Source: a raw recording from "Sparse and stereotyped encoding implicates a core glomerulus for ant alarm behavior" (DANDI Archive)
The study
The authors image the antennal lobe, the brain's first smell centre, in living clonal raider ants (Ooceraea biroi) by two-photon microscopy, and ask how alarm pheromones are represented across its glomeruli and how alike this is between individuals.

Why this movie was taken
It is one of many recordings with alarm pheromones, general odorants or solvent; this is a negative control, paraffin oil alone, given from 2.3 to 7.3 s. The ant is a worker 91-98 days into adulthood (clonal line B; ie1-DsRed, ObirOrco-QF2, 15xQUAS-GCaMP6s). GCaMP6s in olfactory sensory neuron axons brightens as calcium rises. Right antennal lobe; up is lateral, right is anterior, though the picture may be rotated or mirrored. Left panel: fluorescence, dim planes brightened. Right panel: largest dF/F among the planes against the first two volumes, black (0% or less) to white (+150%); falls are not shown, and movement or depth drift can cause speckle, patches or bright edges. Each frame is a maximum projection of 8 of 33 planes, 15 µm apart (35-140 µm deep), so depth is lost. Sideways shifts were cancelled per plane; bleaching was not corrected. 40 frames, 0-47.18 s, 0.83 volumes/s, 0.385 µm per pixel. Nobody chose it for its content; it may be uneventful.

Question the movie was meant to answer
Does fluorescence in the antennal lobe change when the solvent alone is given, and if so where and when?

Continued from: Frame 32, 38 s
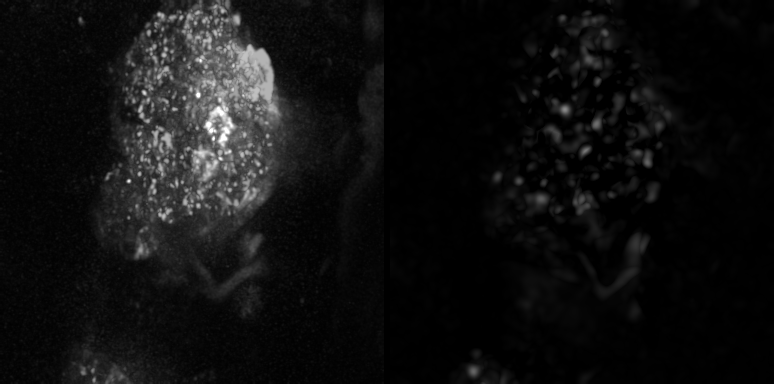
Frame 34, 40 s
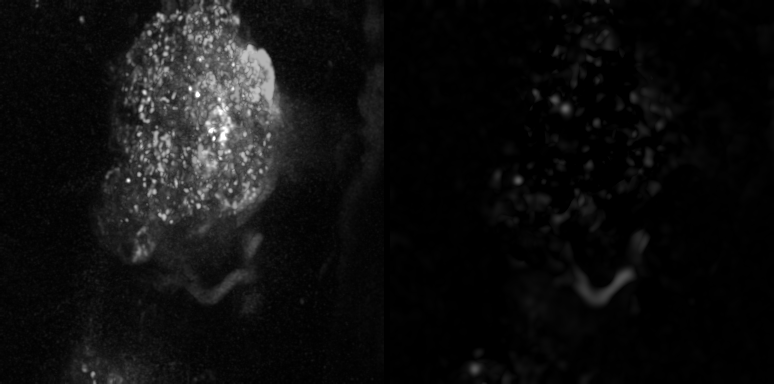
The sensory axons still show no coherent glomerular response nearly 33 s after the paraffin oil stopped. The weak dF/F widespread at 38 s fades over the next two volumes. GCaMP6s could decay at that pace, so spontaneous firing is not excluded by timing alone. However, the ring in the central strand closes into a beaded cluster as the patches fade, which fits terminals leaving the sampled planes better.

The tissue medial to the lobe probably moves again between 39 and 40 s. The V dims slightly, then becomes a thick, smooth bend within one volume, and its dF/F, now the strongest, follows that new shape. The lobe's grains change little in that step, so this is more likely local movement than a shift of the whole brain. The medial-posterior ring stays hollow with a broken rim.

The round spot anterior to the curved strand keeps its place and loses only part of its strength while its neighbours fade, as does another at the lobe's posterior-medial side, over a compact bright grain. Sustained calcium in a few terminals remains possible at both, but neither is tied to the solvent, and lasting displacement could look the same.

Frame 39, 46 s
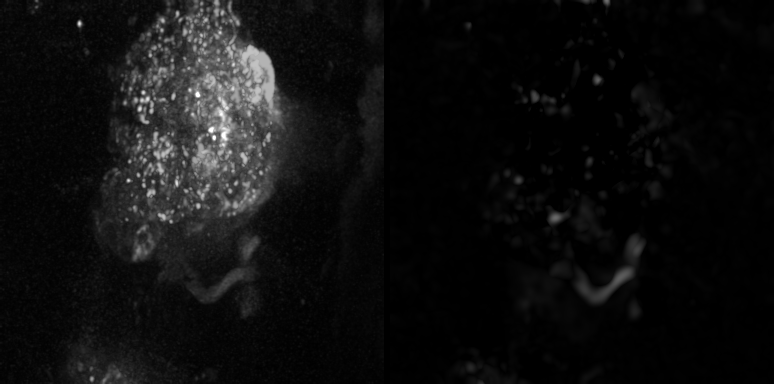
The sensory axons still show no coherent glomerular response nearly 39 s after the paraffin oil stopped. Weak dF/F stays scattered through 42 s, then thins sharply by 44 s. The round spot anterior to the curved strand fades with it, which weakens the case for sustained calcium there; the posterior-medial spot nearly vanishes at 45 s and partly returns by 46 s.

A spot at the lobe's medial margin, faintly raised at 40 and 41 s and lost at 42 s, returns at 44 s and strengthens to about 50% by 46 s. Firing in a few terminals is possible, but at 45 s it is a crescent with a sharp dark edge, as expected when a bright grain shifts sideways or tilts out of its baseline position.

Tissue probably moves again. The medial V splits at 42 s, its dF/F concentrating in the anterior strand, and is smooth again by 45 s. At 42 s the lobe's grains also closely match those at 30 s, a further return to an earlier position. After that the central strand becomes narrower, and beside the curved posterior-lateral strand grains separate and the old pair's weak dF/F returns, so lasting local deformation is likely.

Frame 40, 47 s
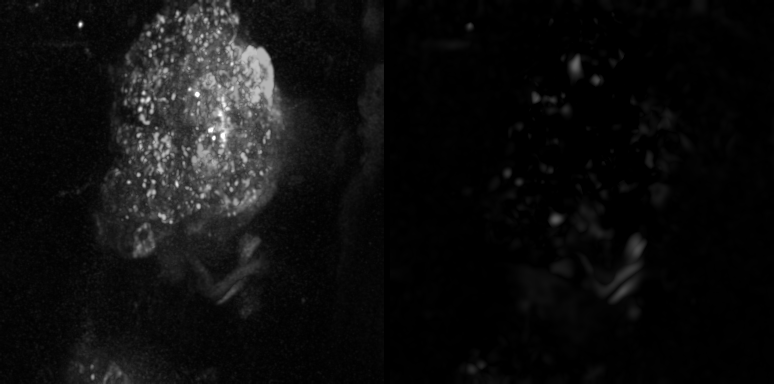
The sensory axons end the recording without a coherent glomerular response, about 40 s after the paraffin oil stopped. Weak dF/F remains confined to small spots. The one at the medial margin keeps its place but loses its tapered extension and becomes round, so sustained calcium in a few terminals is still possible there. An elongated patch in the lateral part of the lobe, faint on and off since about 30 s, suddenly becomes one of the strongest signals; this is the last volume, so whether it lasts cannot be judged.

The tissue medial to the lobe moves once more. Within one volume, the V's smooth bend separates into parallel oblique strands, its dF/F splitting along them, while the medial-posterior ring becomes more angular around its hollow. The lobe's terminals keep nearly the same arrangement, so this is probably a local movement rather than a shift of the whole brain.

Overall, no group of terminals brightened and stayed bright between solvent onset and offset. The lobe's scattered dF/F was lower whenever its grains lay closer to their baseline arrangement, so recurrent tissue movement explains most of it. A very weak or local response, or one within the clipped anterior mass, could have gone undetected.

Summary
Olfactory sensory neurons send Orco-positive axons from the antenna into the antennal lobe. From other work, axons sharing a receptor usually converge on one glomerulus, so an effective odour should brighten a cluster of terminals in place. At 0-1 s the axons showed only resting GCaMP6s fluorescence. During paraffin oil (2.3-7.3 s) they showed only small, local dF/F: an anterior patch reaching about 50% for one volume at onset, a central spot that was also present before the solvent, and a weak posterior-lateral pair from 4 s. None became a coherent glomerular response, and none followed offset. Afterwards, scattered dF/F rose and fell repeatedly, peaking at 27, 31 and 38 s and thinning at 29 and 44 s. It was weaker whenever the lobe's grains lay nearer their baseline arrangement, so the living brain was probably shifting and deforming. Resting lobe fluorescence fell by about 16% over the recording, which bleaching or slow drift could cause. At 47 s the axons ended without a coherent response.

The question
Paraffin oil alone caused no convincing, coherent fluorescence rise in the antennal lobe. The volumes from 2 to 8 s cover delivery and offset, and those at 10-15 s show no delayed glomerular response. In another ant given an alarm pheromone, a glomerulus-sized spot rose at onset and stayed raised through delivery before decaying; the most sustained rise here was weaker and lay at the medial margin. The posterior-lateral pair began 1-2 s after solvent onset, but it vanished during an abrupt shift at 8 s, then peaked at 19 s, long after the solvent. Larger changes along the medial V lie outside the dense terminals and follow its changing outline. The whole-lobe dimming at 8 s was shared by tissue outside the lobe, so it is probably loss of light. The movie therefore answers partly: it argues against a strong or sustained response. It cannot exclude a weak, local or brief one, because movement contaminates dF/F, the two baseline volumes already differ in position, falls are not displayed, the anterior mass is clipped, and this is one trial.

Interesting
1. The brain revisits similar positions: at 22, 30, 34 and 42 s the lobe's grains resemble each other more than volumes equally far apart usually do, and the medial V is split each time. The excursion at 7-10 s was different, and ended at 11 s near the earlier position. Haemolymph pumping or muscle contraction could cause this. I am confident of movement, but not of its source. Faster imaging of a calcium-insensitive label, with simultaneous recording of body movement, would test it.

2. A few posterior-lateral terminals stood above baseline in almost every volume from 4 s to the end, strongest at 19 s, without following the lobe's scattered dF/F. A round spot just anterior to them, from about 23 s, did follow it, as a displaced grain would. Spontaneous receptor-neuron firing is possible at the first site, but confidence is low because nearby strands changed shape. In pupae of this species these neurons do fire spontaneously [PMC13733831]. Repeated odour-free trials, motion-corrected in three dimensions, could be compared before and after silencing the antennal nerve.

3. The weakly fluorescent V lies outside the dense terminals and its changes go with those of the medial-posterior ring more than with the lobe's grains, so the medial tissue may move partly on its own. A similar V appears in another ant, so it is probably normal anatomy: an axon tract, a trachea, muscle or other autofluorescent tissue. Antibody staining for GCaMP, neuronal, muscle and tracheal markers, plus imaging of ants lacking GCaMP, would separate these. The same stains could show whether the hollow ring is a glomerulus, which I think likely, or a cell.

